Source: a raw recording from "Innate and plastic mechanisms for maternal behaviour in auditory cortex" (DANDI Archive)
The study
Mouse pups away from the nest emit ultrasonic distress calls, and virgin females can learn to retrieve them while co-housed with a mother and litter. The authors imaged calcium in excitatory or inhibitory neurons of the auditory cortex of female mice during pure tones, recorded pup calls and calls morphed to be faster or slower, to ask how much of the cortex's sensitivity to pup calls is innate and how experience and oxytocin shape it.

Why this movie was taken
It is one of many recordings, made at baseline and at stages of co-housing. Mouse NV36 (C57BL/6), a co-housed virgin, was imaged in vivo 24 h after she first retrieved pups. Two-photon imaging of a calcium indicator (type not recorded) in excitatory neurons; a cell brightens as calcium rises with firing. Tempo-morphed pup calls (changed interval between syllables) were played; sound times are not stored, so no change can be tied to a call. One grey panel, 0 to 59.14 s, 232 frames about 0.26 s apart, from raw frames 1746-1979 of 2020. Running mean of 3 frames (0.8 s), light smoothing, fixed contrast, 1.5-fold enlargement; no motion or bleaching correction. Scale not recorded; the view may be rotated or mirrored. The excerpt was not chosen for its content and may be uneventful.

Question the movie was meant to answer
Do excitatory neurons change their calcium signal while morphed calls are played, and which cells, when and for how long?

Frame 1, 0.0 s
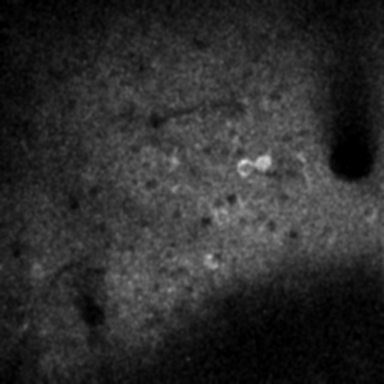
The tissue is auditory cortex of an awake or anaesthetised female (the state is not given), where excitatory neurons receive sound-driven input from the thalamus and from each other. When one fires, voltage-gated channels admit calcium, the indicator binds it and the soma brightens within a fraction of a second, then fades over roughly a second as calcium is cleared. Morphed pup calls test whether these neurons care about syllable tempo, here a day after this virgin first retrieved pups.

At this moment most labelled neurons look quiet or weakly labelled, blending into the diffuse glow of neuropil, the mesh of indicator-filled dendrites and axons. Two neighbouring somata stand out: one is a ring, its indicator kept out of the nucleus, while the other is filled, either because the plane cuts its cytoplasm or because indicator has entered its nucleus. A third bright soma and a faint ring lie nearby. High brightness could mean recent firing or simply much indicator; one frame cannot separate them. Small dark discs are probably nuclei or unlabelled cells. Blood carries no indicator, so a thin vessel crosses as a dark line, and the large dark areas are probably big vessels or their shadows.

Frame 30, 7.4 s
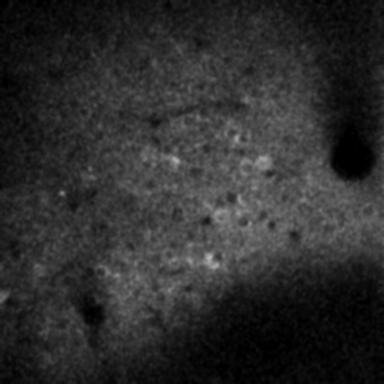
Individual excitatory neurons fire at different moments here, rather than the whole population together. The filled neuron of the pair is still loading calcium at the start: it peaks near 0.8 s, close to saturation, then dims over several seconds and is still slightly bright at 7.4 s. That long tail probably reflects a larger burst or continued spiking, though slow calcium clearance could contribute. Its ring-shaped neighbour loses about half of its extra signal by 0.8 s and nearly all by 1.5 s, so its earlier brightness was mostly recent firing; the tissue slips sideways and refocuses slightly around 1.3 s, which may exaggerate the end of that decline.

Beyond the thin vessel another neuron lights up from 1.8 s, soma and branching dendrites together, as expected if spikes travel back into the dendrites. It peaks at 2.3 s, its branches are gone by about 3.1 s and its soma fades by 4.5 s. The lower bright soma shows no comparable surge, which suggests high resting indicator rather than firing.

Two tiny bright spots around 4.9 s could be dendritic or axonal calcium, but their origin is unclear. Without sound times, these events could be call-evoked or spontaneous.

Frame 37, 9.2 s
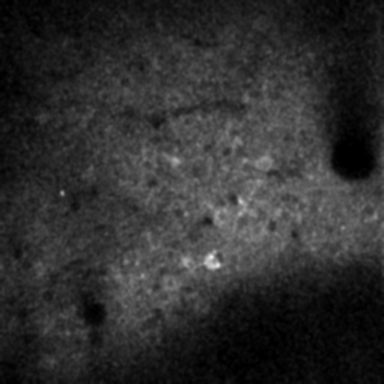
The lower bright soma is now probably firing. It creeps up only slightly from 8.4 to 9.0 s, then brightens clearly by 9.2 s, as expected if spikes are letting calcium in faster than the cell can clear it. This revises the earlier reading: the neuron may carry much indicator at rest, but it is also active. A fainter patch beside it, which may be another soma or one of its own dendrites, and a small spot higher up, next to a dark disc, brighten at nearly the same time. Shared input could explain this, but so could coincidence.

The tissue shifts slightly around 8.2 s, and afterwards some dark discs fade while the thin vessel looks sharper, so the plane has probably moved a little. The brightening continues after the new view has settled, and other bright somata do not rise with it, which favours calcium over refocusing. The filled neuron that was active earlier is dimmer and more ring-like, from calcium clearance, the new plane, or both.

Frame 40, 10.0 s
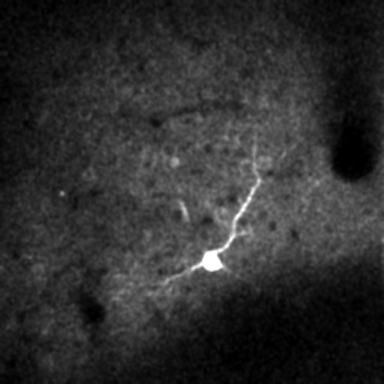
The lower neuron now fires strongly, probably a burst or sustained run of spikes that keeps admitting calcium faster than it can be cleared. Its soma goes from patchy at 9.2 s to fully saturated by 9.7 s, and its dendrites are near their brightest at 10.0 s: a long branching one reaches up to the quiet pair of neurons, and shorter ones leave the opposite side. Spikes travelling back into the dendrites and opening calcium channels there would explain this. The far part of the long dendrite is ahead of its base, at half to two thirds of its own peak by 9.5 s when the base has reached about a third. Local dendritic calcium entry may contribute, although thinner branches also fill faster than thick ones.

Other somata do not join in, so this is one cell's event. The earlier spot near a dark disc lies against this dendrite and may belong to it, weakening the shared-input idea. A separate short segment that lights up alongside could be another of its branches or a different neuron's. The plane also shifts slightly, but not enough to explain such a surge.

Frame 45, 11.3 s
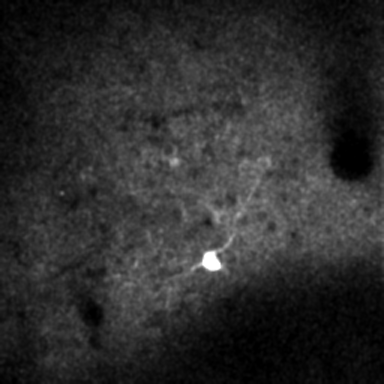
The lower neuron's burst has probably slowed or stopped, and its dendrites are clearing calcium. The far tip and fine side branches fade first, largely gone by 10.8 s. The long trunk then dims steadily, and by 11.3 s only its base and the stump of the opposite dendrite remain distinct. Thin processes have much membrane for little volume, so pumps and exchangers can empty them faster than the soma. The soma still looks fully bright, but it is saturated on this display, so its calcium could be falling unseen; its outline shrinks only slightly.

The separate short segment fades in step with the dendrites, which favours it being another branch of this neuron without proving it. The plane also drifts: the thin vessel blurs and another dark line appears at lower left, so some dendritic loss may be refocusing. A faint forked process beside the trunk emerges during this drift, so it need not be newly active.

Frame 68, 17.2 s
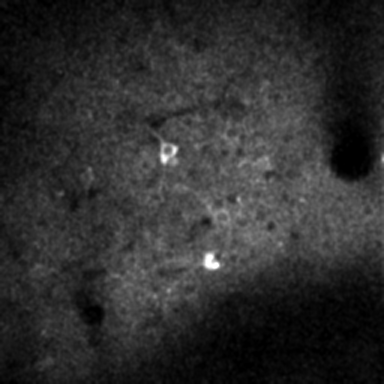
A different excitatory neuron fires, a ring-shaped cell lying close to the thin vessel. It is barely visible at 16.1 s and starts to brighten at 16.9 s; by 17.2 s its cytoplasm is bright around a dark nucleus and thin processes show on opposite sides, probably dendrites filled with calcium by back-travelling spikes. The small compact soma touching it and the pair that was bright at the start stay dim, so nearby excitatory cells are not simply driven together.

The lower neuron's dendrites have cleared by 12.3 s, when the tissue slips briefly and its soma becomes notched. With the tissue still again, the base of its long dendrite lights once more from 13.1 to 14.1 s and the saturated part of its soma grows by about 40% to 14.3 s. A second, smaller burst is therefore likely, followed by slow clearance as the bright part shrinks by 17.2 s.

A compact spot beside dark discs flares from 14.1 s, peaks at 14.6 s and has lost most of its signal by 16.1 s, with at least two weaker ones between it and the lower neuron's surroundings rising together with it. Dendrites or axons of cells outside the plane are likely; focus drift is a weaker explanation for such bright points.

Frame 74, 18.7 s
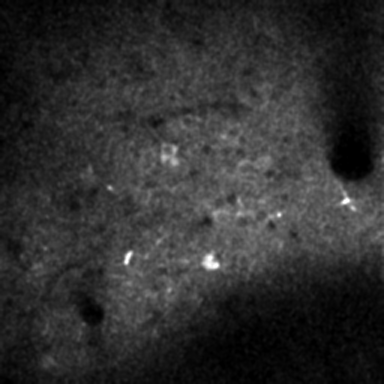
The ring-shaped neuron close to the thin vessel has finished a brief burst. Its soma and dendrites are brightest at 17.4-17.7 s, its processes fade by 17.9 s, and by 18.7 s the soma has lost more than half of its extra signal, so calcium clears with a half-time of under a second and a fainter tail. The lower neuron shows no renewed dendritic signal, and its persistently bright soma changes only slightly.

As the burst fades, calcium probably rises in dendrites scattered across the tissue. From 18.2 s a short rod lights up to one side of the lower neuron, along with a branched process beside the large vessel; two small spots follow by 18.4 s. No soma brightens with them, so they may be dendrites whose cell bodies lie outside the plane, belonging to one widely branching neuron or to several sharing input. Axons are also possible. Their nearly simultaneous onset suggests a common cause, though frame averaging blurs small differences. A slight focus shift accompanies this, but probably cannot alone produce such intense segments.

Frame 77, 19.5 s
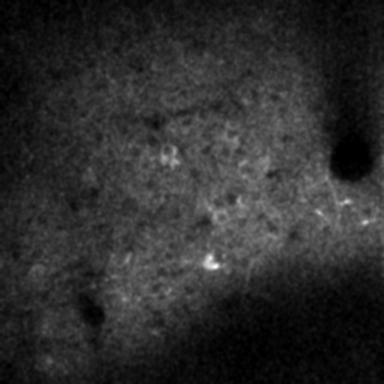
The scattered processes are probably clearing the calcium they took in together. The short rod dims stepwise from 18.7 s to a faint trace at 19.5 s, and the two small spots disappear over the same interval. Their shared decline fits the earlier idea of one widely branching neuron, or several sharing input. Pumps and exchangers could empty such thin processes this fast.

The lower neuron also loses signal: its soma, partly saturated until 18.4 s, falls by about a quarter to 19.5 s and no longer saturates, as expected if its long calcium load is finally clearing. The plane shifts at the same time, with a quiet ring-shaped neuron sharpening in the middle of the tissue by 19.2 s while the thin vessel blurs, so part of both declines may be loss of focus.

Beside the large vessel, the bright branch point dims, while a segment farther out emerges by 19.2 s and another, with a fine process, is clear by 19.5 s. These could be neighbouring parts of the same still-active dendrite entering the plane, or newly active branches. The neuron by the thin vessel goes on fading and the upper pair stays quiet.

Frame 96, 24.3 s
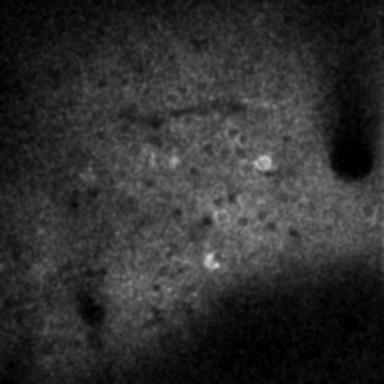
The filled neuron of the upper pair, active at the start, has probably just begun firing again. Its soma is only a faint ring from 20.2 to 23.6 s, then brightens sharply from 24.1 to 24.3 s around a darker nucleus, as expected if a burst of spikes admits calcium into the cytoplasm. The faint ring was already in view and nearby somata, including the touching partner, do not brighten with it, so calcium entry explains this better than refocusing. No dendrites clearly light up yet; they may lie outside the plane or the burst may be small.

The processes beside the large vessel have lost their signal, leaving faint traces at 20.2 s and almost nothing afterwards. Calcium clearance is likely, but the thin vessel also sharpens by 20.2 s, so a focus shift may contribute. The lower soma is dimmer and more C-shaped by 24.3 s, without renewed dendritic signal, which fits slow clearance or a changed plane. The neuron close to the thin vessel finishes its slow tail by about 22 s.

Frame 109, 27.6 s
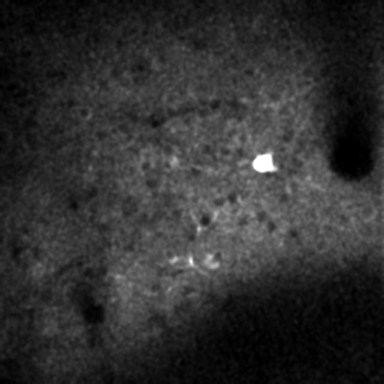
The filled neuron of the upper pair fires twice, and the second burst is far stronger. Its first signal was a small, brief event: it peaks at 24.6 s and has lost about three quarters of its rise by 26.1-26.6 s as calcium clears. From 27.1 s its cytoplasm is bright around a darker nucleus, and by 27.4-27.6 s the whole soma saturates, hiding the nucleus on this display. Calcium is probably entering faster than it can be cleared during a run of spikes. Neighbouring somata stay dim, so refocusing is unlikely. A faint strand between the end of the thin vessel and the large vessel brightens with the soma by 27.6 s; it may be one of this cell's dendrites, though no visible link joins them.

Almost together with this burst, processes beside the lower neuron take up calcium. A short rod, much nearer to the lower soma than the one that lit at 18.2 s, brightens from 27.1 s, joined by 27.6 s by a nearby spot and a forked process around a dark disc. The lower soma does not brighten, so these are probably dendrites of a cell outside the plane. Shared input with the bursting neuron could explain the timing, but so could coincidence.

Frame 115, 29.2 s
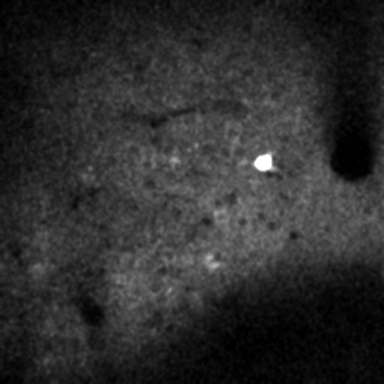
The filled neuron holds very high calcium, while the processes beside the lower neuron lose theirs. Its soma stays saturated throughout, with only short stumps of process at its edges, and its outline shrinks slightly by 28.9-29.2 s. Firing has probably slowed or stopped, but saturation hides the peak and early decay, so continued spiking remains possible. The faint strand near the end of the thin vessel peaks at 27.9 s and fades by about 29 s, as a thin dendrite of this cell would, although a co-active neighbour would look the same.

Among the processes, the fork around the dark disc fades by 28.4 s. A small spot between it and the rod brightens at 27.9-28.4 s, then fades. The rod dims to near background by 28.7 s. The spot's lag could mean later calcium entry in one branch, or a branch crossing the plane. Fast clearance from thin processes fits, but the thin vessel sharpens over the same period, so some of the loss may be refocusing. Faint rings that emerge near the vessel and dark discs are probably quiet neurons coming into focus. The lower soma shows no new burst.

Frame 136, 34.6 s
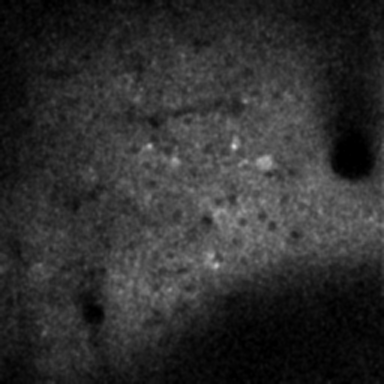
The filled neuron has probably stopped its strong firing and is clearing a large calcium load. Its soma is still saturated at 30.2 s, starts to fall by 31.0 s, dims quickly to 32.8 s and more slowly after that, leaving a modestly bright disc at 34.6 s. This takes several seconds, against about one for the neuron by the thin vessel, as expected if a bigger burst outlasts the cell's pumps and buffers, though sparse late spikes could prolong it. Its nucleus no longer looks dark: calcium may have reached indicator there, or the plane may cut the cell differently.

Thin processes meanwhile show brief signals at separate times: a rod and a thin strand beside the lower neuron at 31.0 s, two spots below the large vessel at 33.8 s, and two compact spots near the upper somata from 34.3-34.6 s. The pair below the large vessel lies at the same two places that lit together near 19.5 s, so these are probably two parts of one branching neuron, or of cells that share input, active again. No soma brightens strongly with any of these, so dendrites or axons of cells outside the plane are likely, but focus drift may contribute.

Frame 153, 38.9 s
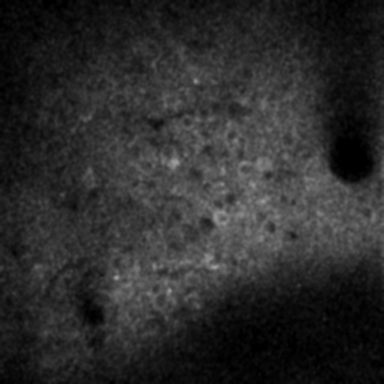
The filled neuron is finishing its recovery, and the tissue as a whole is in a quiet spell with no strong somatic burst. Its soma dims from a modestly bright disc at 34.6 s to near-background by 38.9 s, as pumps and exchangers remove the last of the calcium. The darker centre returns at 36.1-37.4 s, then looks filled again at 38.9 s, so its earlier disc shape probably depended partly on where the plane cut the cell. The two compact spots near the upper somata are brightest at 34.8-35.1 s, fall through 35.3 s and are gone by 36.1 s, consistent with fast clearance from thin processes.

A small ring-shaped neuron on the far side of the thin vessel brightens from 37.9 s, peaks at 38.4 s and largely fades by 38.9 s. The vessel looks much the same just before, favouring a brief, small calcium rise, though a focus shift follows. That shift, which also brings faint rings and a lower dark line into view, probably explains much of the lower soma's late dimming. The ring-shaped neuron above it looks clearer from 36.9 s, more likely through focus than firing.

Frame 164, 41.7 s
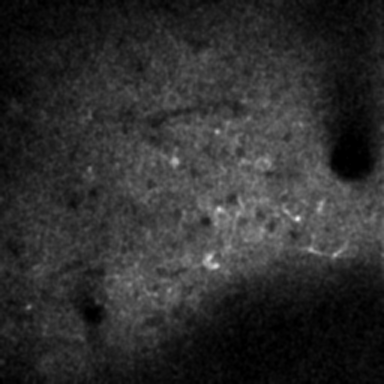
Two separate groups of neuronal processes take up calcium in this interval. By 39.4 s a neuron beyond the thin vessel has fired: its soma and star of dendrites light together, as expected if spikes travel back into the branches. The dendrites fade by 40.5 s and the soma by about 41.2-41.5 s, consistent with a brief burst and faster clearance in thin processes. It lies where the cell active at 2.3 s lay and spreads the same branches, so this is almost certainly that neuron firing again. A forked process far below the lower soma and a curved one amid the dark discs flare at nearly the same time, so shared input is possible, but so is coincidence.

A second group, between the large vessels, starts faintly at 41.2 s and is strong by 41.7 s, probably as dendrites of one or more cells outside the plane. The lower soma brightens alongside, suggesting renewed firing, though without clear dendritic signal. The tissue also slips around 39.2 s, just before the first group, and the filled neuron looks like a ring by 40.5 s, so refocusing may contribute to the somata's changes.

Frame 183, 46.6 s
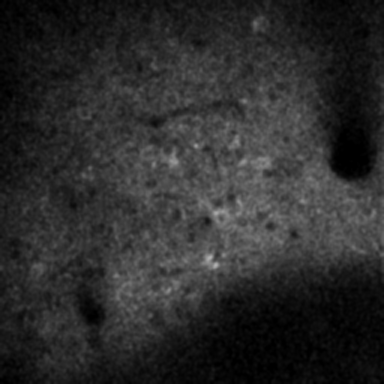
A second wave of calcium runs through processes scattered across the tissue, then the cortex falls quiet. As the group between the large vessels fades by 42.5 s, a long straight process lights up among the dark discs, with a spot near its end, compact spots below the thin vessel and a short rod beside the lower soma. No soma flares with them, so they are probably dendrites of one or more cells outside the plane; their shared timing suggests common input or one branching cell. Most weaken by 43.3 s and are nearly gone by 44.0 s, as expected of fast clearance from thin processes, though focus drift may contribute.

Just behind this wave, two spots between the large vessels flash together at 43.5-44.0 s, at the same places that lit at 19.5 and 33.8 s. Three joint returns favour two branches of one neuron, or cells reliably sharing input.

At 45.1 s a small fork appears below the faint ring-shaped neuron and disappears by 45.8 s, probably brief dendritic calcium. The lower soma dims without dendritic signal, so its suggested renewed firing was at most small. At 46.6 s a soma far beyond the thin vessel brightens modestly.

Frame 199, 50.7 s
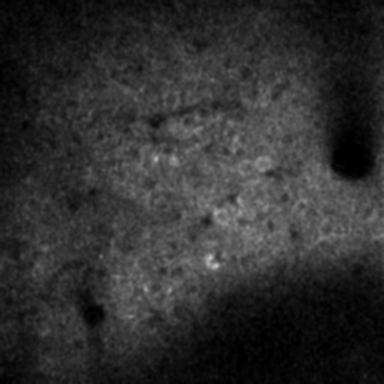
The cortex stays mostly quiet, with no strong somatic burst; excitatory neurons here fire sparsely, separated by pauses of several seconds. The soma far beyond the thin vessel, modestly bright at 46.6 s, is gone by 47.4 s without dendrites lighting up. It did not go on to a sustained burst, so its signal was a small, brief calcium rise or a passing change of plane.

The filled neuron that burst at 27 s looks like a disc at 47.4 s and a pale ring by 50.7 s, with no change in overall brightness, which fits a shifting plane better than spikes.

From 49.7 s a compact spot brightens beside the small bright soma near the thin vessel, peaks at 50.2 s and weakens by 50.7 s, while that soma barely changes. Thin oblique strands appear on both sides of the thin vessel at the same time. Brief calcium in dendrites or axons is possible, but the plane is drifting too. The lower soma remains C-shaped and bright without dendritic signal, so its suspected renewed firing has not developed.

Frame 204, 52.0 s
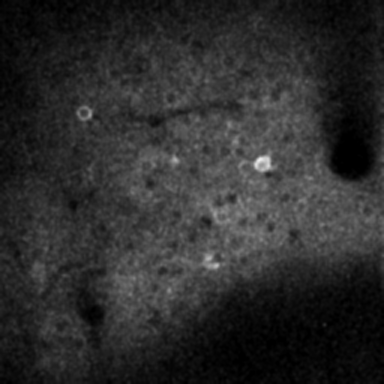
The filled neuron, which burst at 27 s, is firing again. Its pale ring barely changes to 50.9 s, begins to brighten at 51.2 s, and by 51.5 s is a strong ring with a stump of process at one corner. It is brightest at 51.7-52.0 s, so calcium entry and clearance are then about balanced and the event may already be topping out. Its nucleus remains darker than the cytoplasm, and the burst so far is smaller than the earlier one. The faint ring-shaped cell touching it stays dim, again showing that neighbours are not simply driven together.

Far away, past the end of the thin vessel, a crisp ring-shaped soma emerges at 51.2 s and peaks at 51.7-52.0 s, in step with the filled neuron. Shared input could explain the match. The plane shifts slightly then, sharpening the vessel and dark discs, so this cell may partly have come into focus. A process near the large vessels fades by 51.5 s, through clearance or that same shift.

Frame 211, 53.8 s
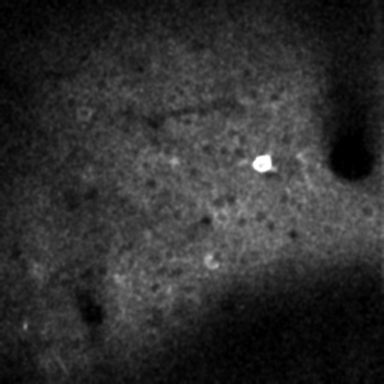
The filled neuron fires twice in quick succession, and again the second burst is much stronger. Its first event dims steadily from 52.2 s to a pale outline by 52.7-53.3 s. It brightens again at 53.5 s and by 53.8 s most of the soma saturates, with stumps of process at its edges, as expected if a new run of spikes outpaces clearance. The weak-then-strong sequence resembles 24-27 s. The touching neighbour shows no comparable rise.

The far ring-shaped soma fades over the same 52.2-52.7 s, then rises again, more weakly, from 53.5 s. Following the filled neuron both times favours a shared calcium event over chance refocusing, although small plane shifts are not excluded.

Beside the large vessel, a hooked process and strand appear from 53.0-53.3 s, slightly before the soma surges, and persist at 53.8 s. A similar hook was lit at 0.0 s, just before the filled neuron's first peak. Nothing visible joins it to that soma, so it is probably another cell's dendrite, perhaps sharing input.

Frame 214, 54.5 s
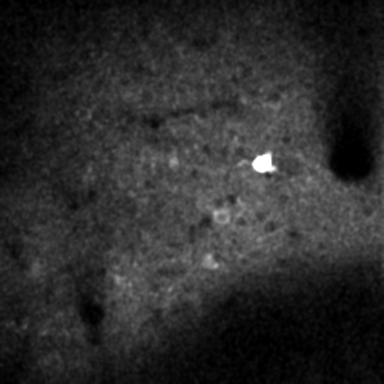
The filled neuron has gone on loading calcium, so this second run of spikes has probably continued, or only just ended. Its slightly darker centre is lost in saturation by 54.0 s, and the stumps at its corners are bright. Saturation hides whether the calcium has peaked. A faint strand between the end of the thin vessel and the large vessel peaks at 54.0 s, just as it did with the 27 s burst; it may be one of this cell's dendrites, or a process reliably active with it. A short curved arc on the soma's other side also becomes more distinct, but it lies where the touching ring-shaped neighbour has its rim, so it is more likely that cell, weakly active or lit by its partner's glow, than a dendrite.

The hooked process and strand beside the large vessel fade over the same interval while the soma stays full. They are therefore probably not simply following its calcium, though thin branches clear faster.

The far ring-shaped soma is still faintly raised at 54.0-54.5 s and then fades. Slight drift probably explains the central ring-shaped neuron sharpening gradually and long oblique strands emerging near the lower dark area.

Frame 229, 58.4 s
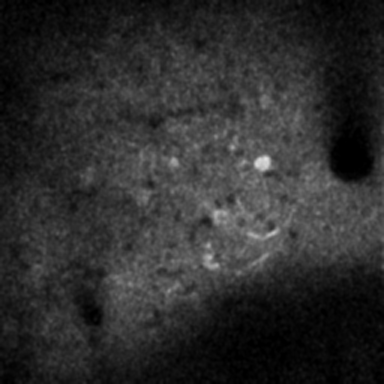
The filled neuron has probably stopped its strong firing and is now clearing calcium. Its soma stays saturated to 56.3 s while its corner stumps shrink, shows internal texture again by 57.1 s, and is a moderately bright disc by 58.4 s. The plateau of nearly three seconds resembles that after the 27 s burst, suggesting a similarly large calcium load. The faint ring of its touching neighbour is clearer at 56.3-57.1 s, without a burst of its own.

As this soma recovers, other processes take up calcium in sequence. A compact spot near the thin vessel and a short process beyond the vessel's end brighten from 57.1-57.3 s, peak at 57.6-57.9 s and fade by 58.4 s. Curved processes below the dark discs are absent at 57.1 s, appear at 57.9 s and are stronger by 58.4 s. No nearby soma surges, so these are probably dendrites of one or more cells outside the plane. Well away from them, a small soma rises modestly from 56.1 to 57.1 s and fades. The vessel also blurs, so drift may contribute.

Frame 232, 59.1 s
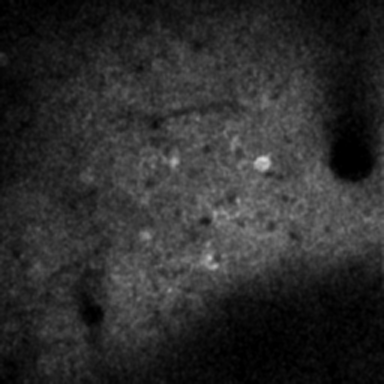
The curved processes below the dark discs have lost nearly all the calcium signal they gained around 57.9 s. Both arcs dim together from 58.6 s and are at most faint traces by 59.1 s, so the event lasted little more than a second. Such fast clearance fits thin dendrites, and the shared fading suits one branching cell or several with common input. However, the thin vessel sharpens while the quiet ring-shaped neuron near the dark discs blurs, so refocusing probably removes some of the signal too.

The filled neuron of the upper pair dims more slowly, and by 59.1 s its rim is slightly brighter than its centre. It is still clearing calcium from the 53.5 s burst, with no sign of new firing. A faint compact spot emerges away from the lower soma from 58.6 s, either a small calcium rise or a cell drifting into focus. The lower soma remains bright without dendritic signal.

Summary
Excitatory neurons here signal sparsely: spikes admit calcium, the indicator brightens, and pumps and exchangers clear it. The most active cell is the filled neuron of the pair bright at 0.0 s. It peaked near 0.8 s, then showed a weak event before a strong burst twice: 24.1 then 27.1 s, and 51.2 then 53.5 s. After each strong burst its soma stayed saturated for about three seconds and took several more to dim. The lower neuron fired strongly from 9.2 s, lighting its dendrites; these cleared by 12.3 s, the dendrite base lit again at 13-14 s, probably in a smaller second burst, and the soma needed until about 25 s to settle. A ring-shaped cell near the thin vessel fired briefly at 17 s, and a star-shaped cell beyond the vessel fired near 2.3 and 39.9 s. Scattered processes, probably dendrites, flared together near 14, 18, 27, 39-43 and 58 s. Most somata stayed quiet. The plane drifted repeatedly, with brief slips near 1.3, 12.3, 19.7 and 39.2 s.

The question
The movie answers this partly. A few excitatory neurons clearly change their calcium while calls are being played. The filled cell is near background between events, saturated at 29.2 s, a pale ring at 50.7 s and still clearing at 59.1 s. The cell near the thin vessel is strong at 17.2 s and has lost more than half of its signal by 18.7 s. The lower neuron is modest at 0.0 s, fully saturated at 10.0 s and still partly so at 17.2 s. Events therefore last from about one second to more than ten.

Whether calls or their tempo cause any of this is not answered, because sound times are missing. Saturation hides peaks, and drift makes weak events uncertain.

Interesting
1. The filled cell's strong events come about 26 s apart, near 0.8, 27 and 53.5 s, and the last two follow a weaker event by two to three seconds. A faint strand lit with the last two, and a hooked process near the large vessel lit just before the first and third, so parts of an ensemble may recur. In trained mice a sparse set of auditory cortical neurons bursts reliably to the learned sound (PMC7459331); whether this cell is like them, follows an internal rhythm or repeats by chance is open. Confidence is low, with three events. Aligning the whole recording to sound times and comparing it with silence would test it.

2. Processes return at the same places without a matching soma in view. Two spots between the large vessels lit together near 19.5, 33.8 and 43.8 s, which favours one branching cell or cells reliably sharing input; axons are possible. Confidence is moderate that calcium rises, low on the source. Fast volumetric imaging with sparse labelling could trace them.

3. Neighbours can differ while distant cells match. The touching pair was bright together at 0.0 s, but the ring cell brightened at most slightly during its partner's later bursts. A far ring-shaped soma rose and fell with the filled cell at 51-54 s, yet not at 24-28 s. Their inputs may overlap only partly. Confidence is moderate for the difference, low for the cause. Motion-corrected, unsaturated traces over many trials, or paired recordings, would test it.

